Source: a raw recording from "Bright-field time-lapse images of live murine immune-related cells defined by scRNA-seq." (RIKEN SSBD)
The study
The depositors filmed single live mouse cells without labels, isolated each with an automated cell picker and profiled it by single-cell RNA sequencing, which assigned its type. One set covers three cell lines (T cell, leukemia, hematopoietic progenitor), apparently imaged as a mixture (inferred from the file name); another covers primary blood CD4+ T, CD8+ T and B cells.

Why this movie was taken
It is one of many recordings in a collection pairing label-free movies with sequencing-defined cell types; it was not chosen for any event and may be uneventful. It shows one cell typed as the leukemia line. Greyscale bright field, one focal plane, Nikon Ti2-E inverted microscope, 20x objective; brightness is optical contrast and depends on focus, not a reporter. 30 frames, 1 min apart, 0 to 29 min. The field is a 32 x 32 µm crop (0.08 µm per pixel as shown, enlarged 4x from 100 x 100 px), with one fixed contrast and no frames dropped or averaged. The crop appears re-centred on the cell in each frame (inferred), so travel across the dish cannot be read. No treatment, stimulus or control is recorded; medium, temperature and substrate are unknown.

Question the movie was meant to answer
No specific question is recorded; what do this cell's shape, outline and internal contrast look like over 29 min, and do they change?

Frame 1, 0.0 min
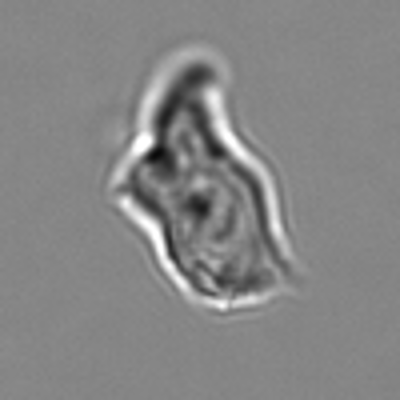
This is a single living mouse leukemia-line cell, later typed by its transcriptome. Beneath its membrane, an actin-myosin cortex sets the shape: in leukocytes generally, actin polymerisation pushes out protrusions, myosin contraction retracts the rear and raises internal pressure, and adhesions decide whether a corner holds or slips. A cell with little adhesion and even cortical tension would round up.

This cell is instead polarised and under uneven tension. It stretches about 20 µm long and 9-10 µm across its body, with a blunt lobe narrowing from one end, a pointed corner on one flank and a thin tip at the opposite end. The concave edges between these points suggest membrane pulled taut between attachment sites, so the cell is probably adherent and perhaps migrating. One still cannot show which end leads. The lobe could be a leading protrusion or a retracting uropod, and its softer outline suggests that it sits at a different height from the body.

The wide body probably holds the nucleus; its dark spot could be a nucleolus or a cytoplasmic granule, which unlabelled contrast cannot settle. The outline is continuous, with no sign of blebbing or lysis. With no stimulus recorded, the movie samples spontaneous behaviour: whether this polarity persists, reverses or collapses.

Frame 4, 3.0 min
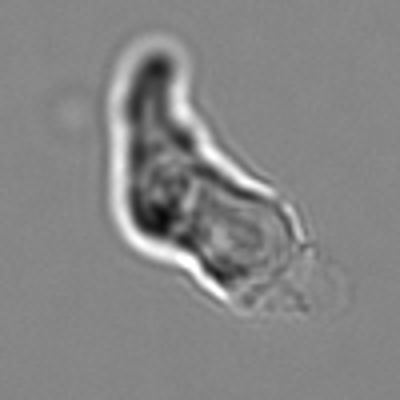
The cell now shows which end probably leads: it has pushed a very thin, fan-shaped sheet about 5 µm beyond its body, opposite the lobe. That end was a narrow, folded tip at 1 min and a broad, ragged edge at 2 min, so the front is rebuilt within a minute or two. Such speed fits actin polymerisation driving a ruffling lamellipodium. A bleb is less likely, because the sheet is flat and irregular rather than a smooth dome.

The blunt lobe persists throughout and keeps its thick, smooth outline, so it now looks more like a uropod than a leading protrusion, probably held by myosin contraction. The flank corner was gone by 1 min, so any attachment there was brief.

The body swings and bends between the two ends, carrying its dark granular material toward the rear bend. The lobe's tip stays within about 0.6 µm of the same place relative to a faint out-of-focus spot beside the cell. If that spot is stationary, the cell is not travelling: its rear stays put while the front extends away from it.

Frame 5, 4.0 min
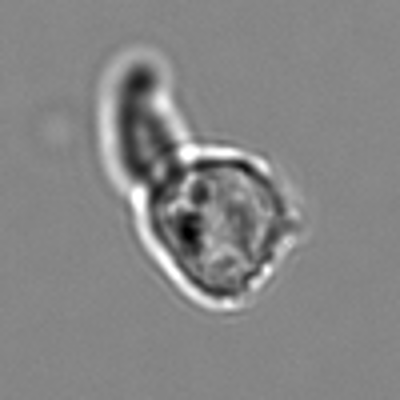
The leukemia cell has withdrawn most of its leading sheet and gathered its contents into a rounded body about 11-12 µm across, so protrusion has given way to contraction. Only a ragged rim and a small stub, 1-2 µm long, remain at the front. Lamellipodia elsewhere often retract this way when actin assembly slows or new adhesions fail to hold. The sheet could also have folded upward as a ruffle, which one focal plane cannot exclude.

The rear lobe now joins the body at an abrupt neck, making the cell hand-mirror shaped, as polarised leukocytes often are. The dark granular material has left the former bend and sits inside the body just ahead of the neck. Cortical contraction at the rear probably helped push cytoplasm forward. The neck is not evidence of division, since no spindle or dividing nucleus is visible.

Relative to the out-of-focus spot, the lobe's tip barely moved, so this interval gives no clear support for forward travel. Polarity persists although the front collapsed.

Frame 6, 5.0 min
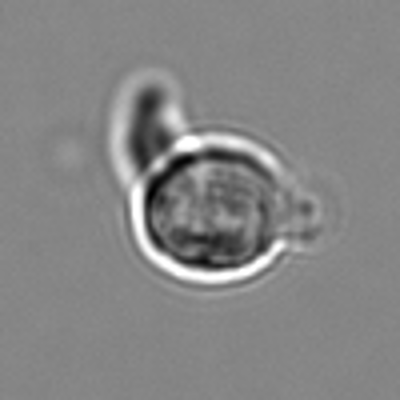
The leukemia cell is still contracting, and its body has become a nearly round sphere about 11 µm across. Its smooth outline replaces the ragged rim and straight flanks, as expected when cortical tension evens out and attachments along the sides give way.

The lobe shortens from about 9 to 6.5 µm. Its tip keeps its position relative to the out-of-focus spot, as it has since the start, while the body moves roughly 4 µm toward it. If that spot is fixed, the tip is probably anchored and the body is being drawn back to it. The lobe is then a held tail rather than a uropod trailing behind forward travel.

Opposite the lobe, the stub has become a thin, two-pronged protrusion about 3 µm long. Its tip reaches only about 1 µm further out relative to the spot and is carried about 3 µm sideways with the body, so it is not held to the substrate. It probably stands out mainly because the body drew back, with some actin-driven growth possible.

The compact dark mass has given way to a broad band, suggesting that the contents shifted or the body rolled. The edge now crossing the neck probably reflects overlap at different heights; it does not establish division.

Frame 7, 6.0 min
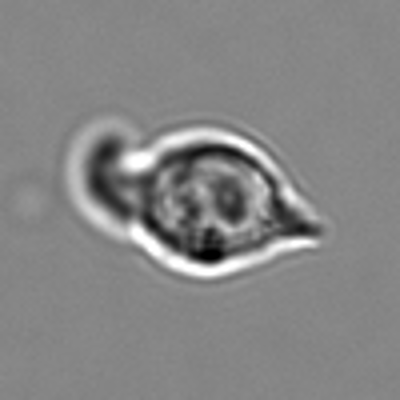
The leukemia cell has lost its round shape within a minute and drawn out into a lemon-shaped body with a tapered point. Cortical tension has therefore become uneven again, so the rounding was a passing contraction.

The lobe keeps its place relative to the out-of-focus spot, while the body swings about 5 µm around it, through roughly 30-40°. If the spot is fixed, this strengthens the case for an anchored lobe acting as a pivot. Active shape change or a gentle flow could drive the swing.

The two thin prongs have been replaced by a single thicker taper, whose tip moved 4-5 µm with the body. This end is therefore still free of any lasting hold on the substrate, unlike the lobe. Local actin growth or a sheet folding together could shape the taper.

The edge across the neck has opened into a broad connection, supporting overlap rather than division. A dark oval in a paler zone may be a nucleolus in the nucleus, while a dense mass now sits against the flank, consistent with the body having rolled.

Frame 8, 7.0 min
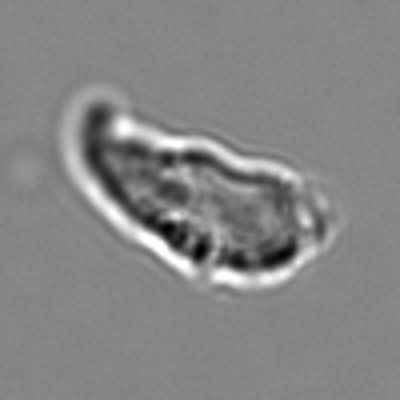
The leukemia cell has re-extended, going from a lemon shape to a slanted, elongated body about 22 µm long and 8-9 µm across (previously about 20 by 11 µm). Its neck has vanished as the lobe and body merged, so the constriction was temporary and cytoplasm has probably flowed back through it.

The sharp taper has become a broad end with thin, folded margins, resembling the earlier ruffling sheet and probably rebuilt by actin polymerisation. Relative to the out-of-focus spot, this end advanced about 2 µm while the lobe's outer tip moved less than 1 µm. If the spot is fixed, the cell is stretching from an anchored end rather than migrating as a whole.

The body also swung sideways by several micrometres. Its dark mass has spread into clumps along one flank, beside a small gap in the edge contrast that more likely marks a crease than rupture. The oval seen before can no longer be followed confidently, weakening its identification as a nucleolus.

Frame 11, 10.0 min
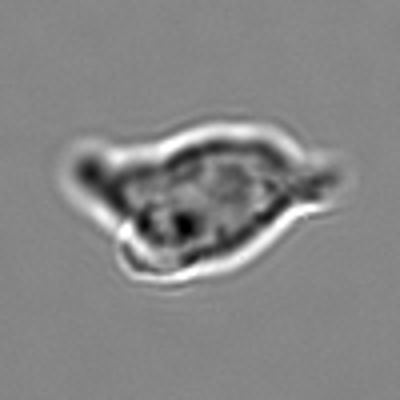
The leukemia cell goes through another cycle of protrusion and contraction, then opens a new outlet beside its lobe. At 8 min the neck has re-formed and the front is a broad, ragged sheet, but by 9 min the front has shrunk to a small stub and the body has rounded into a lemon shape. By 10 min the stub has regrown to 3-4 µm, while the lobe has shortened from about 9 to 5 µm since 8 min.

A smooth, granule-free bulge about 5 µm wide appears on the flank next to the lobe within the last minute. An inner edge still separates it from the body, which suggests a bleb: contraction probably raised internal pressure and pushed membrane off its cortex. A thin actin-driven sheet or overlapping fold is also possible.

The dark granules stay near the neck from 8 min, with a paler, probably nuclear region ahead, so internal polarity outlasts the changing front. The edge gap seen at 7 min closed by 8 min, supporting a crease. The reference spot is gone, so anchoring can no longer be tested.

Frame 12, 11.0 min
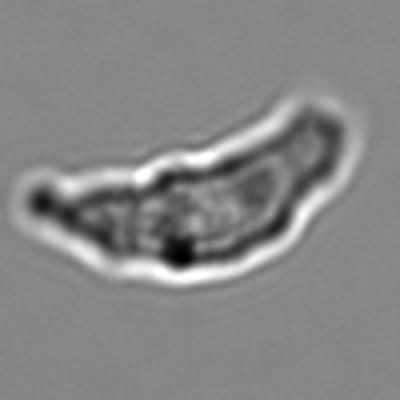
The leukemia cell has stretched out from its contracted state, lengthening from about 21 to 26 µm while its body narrows from about 10 to 7 µm. Elongation with thinning fits redistribution of existing cytoplasm, with no need for swelling.

The frayed stub has given way to a blunt, smooth-edged, granule-poor protrusion about 5 µm wide, bent to one side. It looks thicker than the earlier ruffling sheets, so pressure-driven cytoplasmic flow may have helped actin extend it. The opposite end tapers to a small dense knob, more like a uropod or held tail than the former broad lobe.

The flank bulge and its inner boundary are gone within the minute. A bleb regaining its cortex could do this, but so could a fold flattening as the cell stretched.

A pale oval with a curved front boundary and a dark patch inside is probably the nucleus, now elongated toward the protrusion. The separate dark granules have become one mass against the flank, through clustering or overlap. The faint line across the tail may be a crease and does not establish division.

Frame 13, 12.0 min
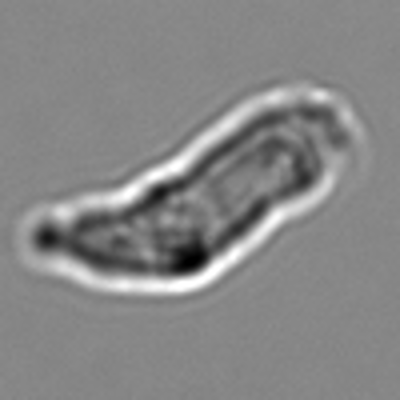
The leukemia cell has stopped lengthening, at about 26 µm, and is filling its new front with material from behind. The probable nucleus's curved front boundary now lies about 3.5 µm behind the leading edge, compared with 5-6 µm a minute ago, and about 2 µm further from the dark mass. The formerly narrow, bent protrusion has become a straighter, wider cylinder that the pale zone almost fills. Rear contraction probably pushed cytoplasm and nucleus forward, though pulling from the front is also possible. Only a thin, uneven cap lies ahead, consistent with a small actin-rich sheet or fold.

The rear changes less: its dense knob persists on a short stalk and remains about 11.5 µm from the dark mass, supporting a held tail or uropod that is not yet being drawn in. The mass stays at the bend on the same flank. The line across the tail has gone, favouring a crease over division. The dark patch inside the pale oval is no longer distinct, so calling it a nucleolus remains unsafe. Net migration cannot be measured here.

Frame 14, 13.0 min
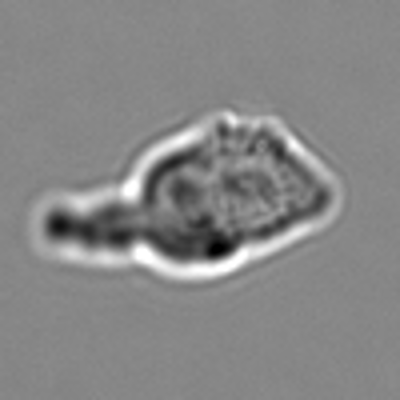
The leukemia cell has collapsed its extended front and gathered its contents into a broad, angular body, shortening from about 26 to 23 µm while widening from about 8 to 11 µm. The loss is one-sided: the front tip now lies about 10 µm from the dark mass instead of 16-17 µm, whereas the rear knob remains 12-13 µm from it. Front retraction, rather than tail retraction, therefore shortened the cell, probably through cortical contraction as protrusion or attachment failed there.

The wedge-shaped rear has narrowed into a dense tail about 7 µm long, with an abrupt neck. Contraction there probably squeezed cytoplasm into the body, restoring the earlier hand-mirror shape.

A ragged stretch of edge about 5 µm wide appears on the flank opposite the dark mass. It could be a new actin-driven ruffle or membrane wrinkled by shortening. The smooth pale oval has given way to mottled texture, so the probable nucleus can no longer be located; it may have rounded, rotated or been covered by granules.

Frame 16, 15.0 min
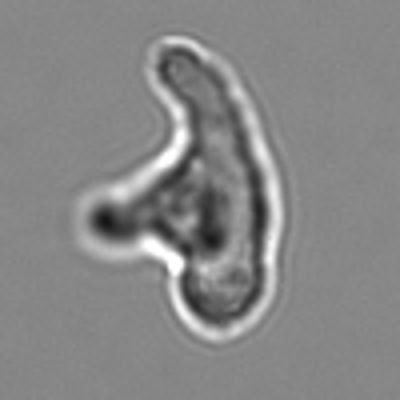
The leukemia cell has replaced its single front with two opposing ones, spreading crosswise to its tail into a T about 23 µm from arm to arm. The pointed front was gone by 14 min, when the cell was triangular, with one corner near the earlier ragged flank and a sharp, pronged edge on the flank near the dark mass. By 15 min the first corner has become a smooth, curved arm whose tip is about 15-16 µm from the mass, up from about 12 µm, while the prongs have become a rounded lobe. The first site supports the 13 min reading of a new ruffle over simple wrinkling. Two actin-driven fronts probably now compete for cytoplasm, although pressure or body rotation may contribute.

The tail knob now lies about 9 µm from the dark mass instead of 13 µm, mostly by 14 min. Since the narrow tail itself was still 7-8 µm long at 14 min, the granules may have moved toward it, and tail retraction is not proven. Granules remain at its base and both arms are granule-poor, so front-rear polarity survives. Cytoplasm is continuous between the arms, with no furrow to suggest division.

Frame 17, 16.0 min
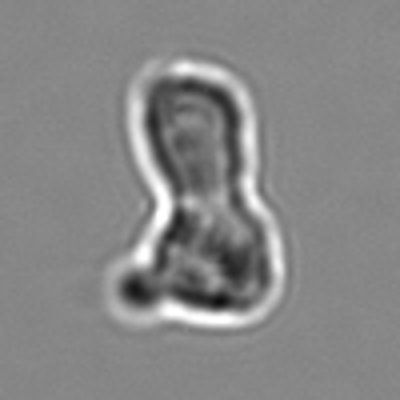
The leukemia cell has settled the contest between its two fronts: the curved arm has won, and the opposing lobe has been absorbed into the granular rear. The arm straightens and widens from about 4 to 7 µm, and its tip now lies about 18 µm from the tail knob instead of 15 µm. Meanwhile the lobe's far edge draws in from about 13 to 9-10 µm. Contraction on the losing side probably pushed cytoplasm into the surviving front, although body rotation could account for part of this.

The tail's stalk has almost disappeared, leaving a compact knob about 3 µm wide at one corner of the rear. Its persistence as a separate knob fits a contracted uropod remnant. Dark granules have spread into several clumps behind a waist, while the arm stays granule-poor, so front-rear sorting is restored along one axis. Faint curved lines inside the arm could mark the nucleus moving forward, or a surface fold. The waist is broad and open, resembling earlier transient necks more than a division furrow.

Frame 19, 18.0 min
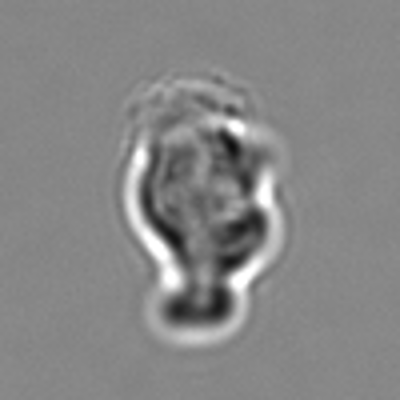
The leukemia cell empties its rear into its front, then turns that front into a thin, ruffling sheet. By 17 min it has lengthened from about 20 to 24 µm, and its constriction lies about 17 µm behind the front instead of 10 µm, with most granules now ahead of it. Cytoplasm has therefore passed forward, probably squeezed by rear myosin contraction; either the ring shifted rearward or the old waist relaxed and a new one formed.

By 18 min the body shortens and widens to about 12 µm. The smooth, blunt front gives way to a ragged sheet extending about 4 µm ahead, as expected for renewed actin-driven ruffling. A blurred bulge on the adjacent flank could be a small bleb or a raised fold.

The rear segment shrinks into a dense, broad lobe that absorbs the knob, supporting a contracting uropod. A pale strip through the neck suggests continuous cytoplasm, and the contents remain unequal, so division is unlikely.

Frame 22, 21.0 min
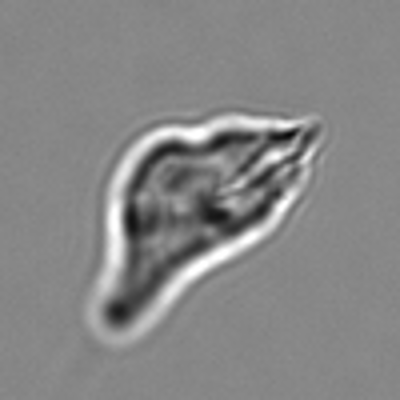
The leukemia cell relaxes its rear constriction, then turns its front sharply. By 19 min the tight neck has opened into a tapered wedge, further evidence against division, and the broad rear lobe has narrowed to a dense tail. The contractile ring there probably loosened, letting cytoplasm redistribute. The front is meanwhile a wide fan fringed by delicate ruffles, and by 20 min a blunt, thin sheet. At 20 min a dark, round body with a pale rim also shows just ahead of the tail.

The fastest change comes in the last minute: the tail-to-tip axis swings by about 50-60°, the ragged sheet's former side becomes a smooth, rounded shoulder, and a pointed front appears toward the opposite flank. Lengthwise creases about 9 µm long suggest a sheet gathering into folds as it narrowed. Either the old sheet swept sideways, or it retracted while actin built a new front; one-minute sampling cannot decide.

The tail persists as the steadier pole. A faint streak trails from it at 19, 20 and 21 min and keeps the same direction while the body turns, so it is probably a retraction fibre or membrane tether holding the tail to the substrate, rather than background.

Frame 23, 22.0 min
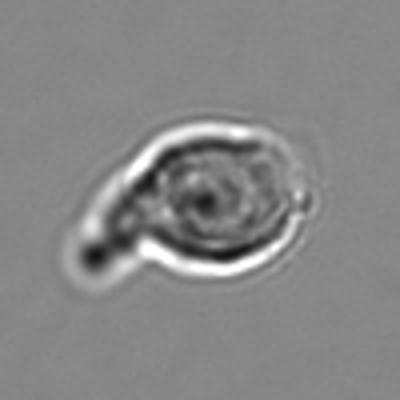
The leukemia cell pulls in its creased, pointed front and gathers its contents into a smooth oval body, returning to the hand-mirror shape. It shortens from about 23 to 19 µm, and only a dense nub about 1 µm wide remains at the tip. The long folds vanish with the point, supporting the idea that the sheet was gathering and withdrawing at 21 min. Cortical contraction probably evened out tension along the flanks while actin assembly or attachment failed at the front.

The tail-to-tip axis swings another 25-30°. The tail joins through a sharp notch on one flank but a nearly straight edge on the other, which suggests bending or uneven contraction rather than a symmetrical ring.

Curved lines now enclose a rounded zone about 6 µm across with a dark spot inside, probably the nucleus and perhaps a nucleolus, although folds or granules could produce them. The front margin beyond is faint and granule-poor, so it may be a thin new sheet or a shallow bleb. The dense tail persists through this further front collapse.

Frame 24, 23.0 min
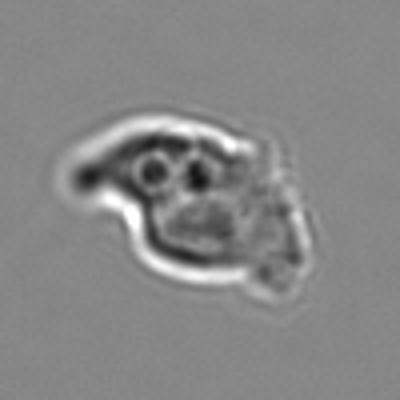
The leukemia cell rebuilds a broad front within a minute of the last collapse. The faint margin and nub have given way to a thin, ragged sheet about 11 µm wide that reaches 4-5 µm beyond the thicker body. Its irregular edge and small folds favour an actin-driven lamellipodium over the shallow bleb considered at 22 min. The front thus recovers while the dense tail persists, now as a tapered point. The tail-to-front axis swings by roughly 30°, and the notch stays on the same flank, so uneven contraction or bending continues to steer the body.

Two dark, rounded bodies about 2 µm across now sit near the tail base along the convex flank, one with a sharp pale rim. A similar rimmed body lay near the tail base at 20 min, so these are probably existing large granules, vacuoles or lipid droplets that came back into focus as the cell turned, not structures formed within the minute. A greyer oval beside them, about 6 by 4 µm, may be the nucleus. The dark spot at 22 min may have been one of these bodies, which weakens its reading as a nucleolus.

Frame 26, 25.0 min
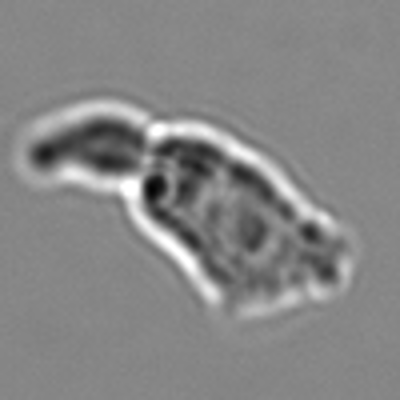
The leukemia cell stretches from about 20 to 27 µm: its body extends first, and a new neck then forms between body and rear. By 24 min the ragged sheet has become a smooth, blunt cylinder, with a shallow waist at mid-body. By 25 min that waist has smoothed out, and the front has spread again into an uneven, probably actin-driven margin about 11 µm wide.

The persistent notch now faces a second one on the convex flank. This more symmetrical neck fits a band of actomyosin contraction better than the bending or one-sided contraction suggested earlier. Behind it lies a granule-poor tail about 9 µm long.

A dark, rounded body lies about 9 µm from the tail tip, just ahead of the neck. It is probably the rimmed one, which lay 5-6 µm from the tip at 23 min and already about 9 µm from it at 24 min. Cytoplasm therefore moved forward, or the tail lengthened, before the neck closed in behind it; its partner can no longer be followed. The line across the neck more likely marks a fold than division, because the contents remain unequal and earlier necks reopened.

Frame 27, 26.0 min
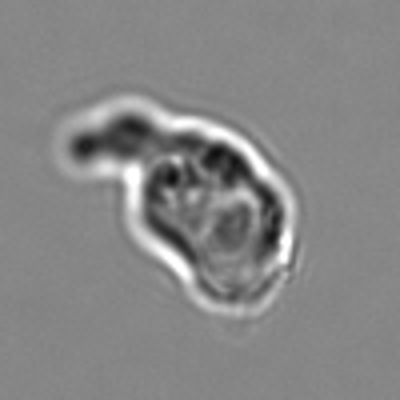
The leukemia cell contracts from both ends, shortening from about 27 to 20 µm while its body widens to about 11 µm. The ragged front gives way to a smooth, narrow cap as the tail-to-front axis swings by 20-25°, so actin protrusion has probably failed on one side while cortical tension gathers the cytoplasm.

The rear also draws in: its lobe shortens from about 9 to 5-6 µm, and its tip ends up closer to what is probably the same dark, rounded body (about 7 µm away, from 9 µm). The second notch has nearly flattened and the line across the neck is gone, while the original notch persists. The more symmetrical constriction at 25 min was therefore brief, which is further evidence against division.

Granules pile up along the convex flank. A grey oval about 3 by 4 µm now sits inside a pale rim, near where a dark patch lay before. It may be the nucleus or a large nucleolus within it, but a vacuole remains possible.

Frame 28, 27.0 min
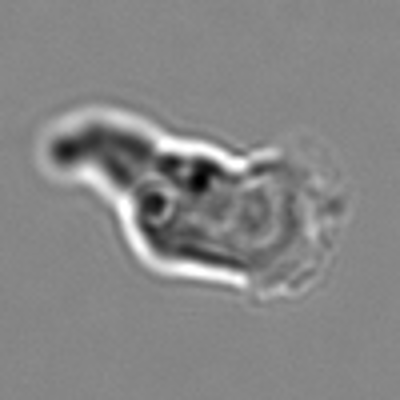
The leukemia cell re-extends within a minute, lengthening from about 20 to 24 µm and rebuilding a thin, frilled sheet 4-5 µm beyond its thicker body. The smooth cap of 26 min is gone, and the tail-to-front axis swings about 30° back toward the convex flank. Actin probably pushed out a new lamellipodium there; the many fine folds make a bleb unlikely.

The rear relaxes too. The notch that had persisted since 22 min opens into a gentle taper, and the tail widens into a wedge merging with the body, so that uneven contraction has eased. The convex flank is now dented just behind the sheet.

Granules that lined this flank gather near the tail base, restoring a granule-poor front. One dark body again shows a sharp pale rim and may be the rimmed one from 23 min, back in focus. The grey oval is now two vague patches behind a curved boundary, which fits nuclear contents better than one vacuole, though overlap could mislead.

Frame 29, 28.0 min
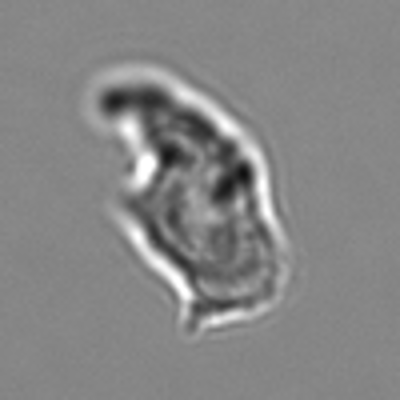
The leukemia cell bends sharply and withdraws its frilled sheet, shortening from about 24 to 20-21 µm while its tail-to-front axis swings 40-45° toward the notched flank. The notch returns as a deep indentation beside a hooked tail, so the easing of one-sided tension at 27 min was brief.

The dark body nearest the notch, probably the rimmed one, now lies about 7 µm from the tail tip instead of 9 µm. The dark pair along the convex flank stays near 12 µm, and the dent there has smoothed out. Shortening on one side only suggests cortical contraction along the notched flank, although the cell could also have rolled.

The front is now a nearly straight, smooth margin with a spike 1-2 µm long at one corner, probably a folded remnant or retraction fibre of the sheet. A faint, blunt corner beside the notch may be a new thin protrusion. Two vague patches still lie within curved boundaries, which modestly supports nuclear contents.

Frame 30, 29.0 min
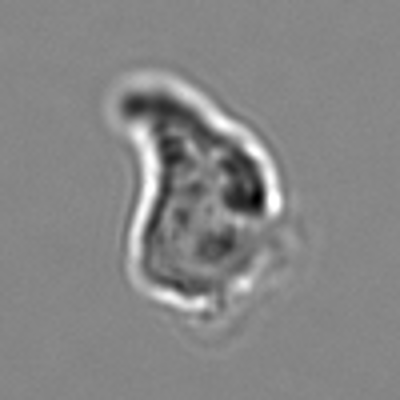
The leukemia cell draws its thick body in further, from about 20 to 18-19 µm, while a very thin, frayed sheet appears to spread 2-4 µm from the front and convex flank. The bright edge there breaks into faint, irregular margins, but the contents stay in place, favouring a low actin-driven lamellipodium over rupture. A shallow bleb seems less likely, and the faintest outer arc may be only diffraction.

The deep notch opens into a smooth, concave flank and the blunt corner beside it disappears, so that corner did not become a lasting front. One-sided tension has eased again, but the dense, hooked tail persists. The dark body near it lies about 5 µm from the tail tip instead of 7 µm, and the convex-flank pair merges or overlaps with other granules in a crescent ending abruptly behind the sheet.

One of the vague patches sharpens within a paler zone, consistent with a nucleolus. Over 29 min, the cell repeatedly rebuilt its front and never divided. Its body swept about 180° around the tail by 20 min and then about 150° back, which fits an anchored cell searching around its tail rather than one migrating away, although net migration stays unmeasured.

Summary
This leukemia-line cell behaves like a polarised, amoeboid leukocyte: a restless front is coupled to a steadier, probably anchored rear. Actin polymerisation probably builds the front, while actomyosin contraction shapes the rear and drives cytoplasm forward; neither was labelled. The cell spread a thin sheet at 3 min, rounded by 5 min and re-extended at 7 min. After contracting at 9-10 min, it stretched to about 26 µm at 11-12 min, then collapsed its front at 13 min. At 15 min it held two opposing fronts in a T shape; one won by 16 min. Sheets returned at 18, 23, 25 and 27 min, with contractions at 22, 26 and 28 min, and a faint sheet appeared at 29 min. Beneath these fast cycles runs a slower one: the body turned about 180° around its tail in the first 20 min, then about 150° back by 29 min. Over the first 7 min the tail tip stayed within about 0.6 µm of its mean position relative to a nearby spot, and at 19-21 min a faint streak trailed from it. The rear varied from lobe to knob to hooked tail but usually remained recognisable, and dark granules mostly stayed behind a granule-poor front. Necks formed and reopened without division. The cell thus shuttles cytoplasm between protrusion and contraction while pivoting on one persistent rear pole.

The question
The movie answers the descriptive question clearly: shape, outline and internal contrast all change, often within a minute. Length ranges from about 18 to 27 µm, and shape from nearly round (5 min) to elongated (7, 12 min), T-shaped (15 min) and hooked (29 min). The front alternates between smooth, thick edges (15 min) and thin, ragged sheets (23, 29 min). Granules cluster, spread and regroup, although rolling and focus contribute to their contrast. It answers only partly why these changes occur, since actin, myosin and adhesions are unseen. Net migration cannot be read from a re-centred crop; if the spot was fixed, the rear did not travel in the first 7 min, and later travel is unknown. Two other leukemia-line cells in the collection also keep a knob-like tail behind a changing front, whereas one T-line cell stayed nearly round. So few cells cannot define a type.

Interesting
1. The front collapses and regrows every few minutes while the body pivots on its tail (3-7, 20-23, 25-29 min). This could reflect an excitable actin network opposed by a stable, tethered uropod. I am confident of the pattern, less so of the mechanism; a held tail is best supported at 0-7 min. Uncropped imaging with fixed landmarks would test anchoring, and F-actin and myosin reporters with Arp2/3 or ROCK inhibition would test the cycle.

2. Two fronts compete, and one absorbs the other's cytoplasm within about a minute (15-16 min). In neutrophils, membrane tension limits secondary fronts (PMC4900667), and split HL-60 fronts seem to be coordinated largely through mechanical interactions (PMC10150694). Something similar could select the winner here, but I am only moderately sure, because rotation could contribute and this happened once. Many cells could be filmed in 3D with a tension probe or a Rac activity reporter.

3. Rounded dark bodies about 2 µm across, at least one rimmed, lie near the tail base (20, 23-25, 27 min), probably lipid droplets, vacuoles or large granules. They may be carried by cytoplasmic flow or held at the rear by microtubules. Their identity is uncertain. Lipid and lysosome dyes with z-stacks would identify them. Nocodazole would test microtubule positioning, but it also destabilises the T-cell uropod (PMC2808253), so loss of the tail would have to be scored separately.

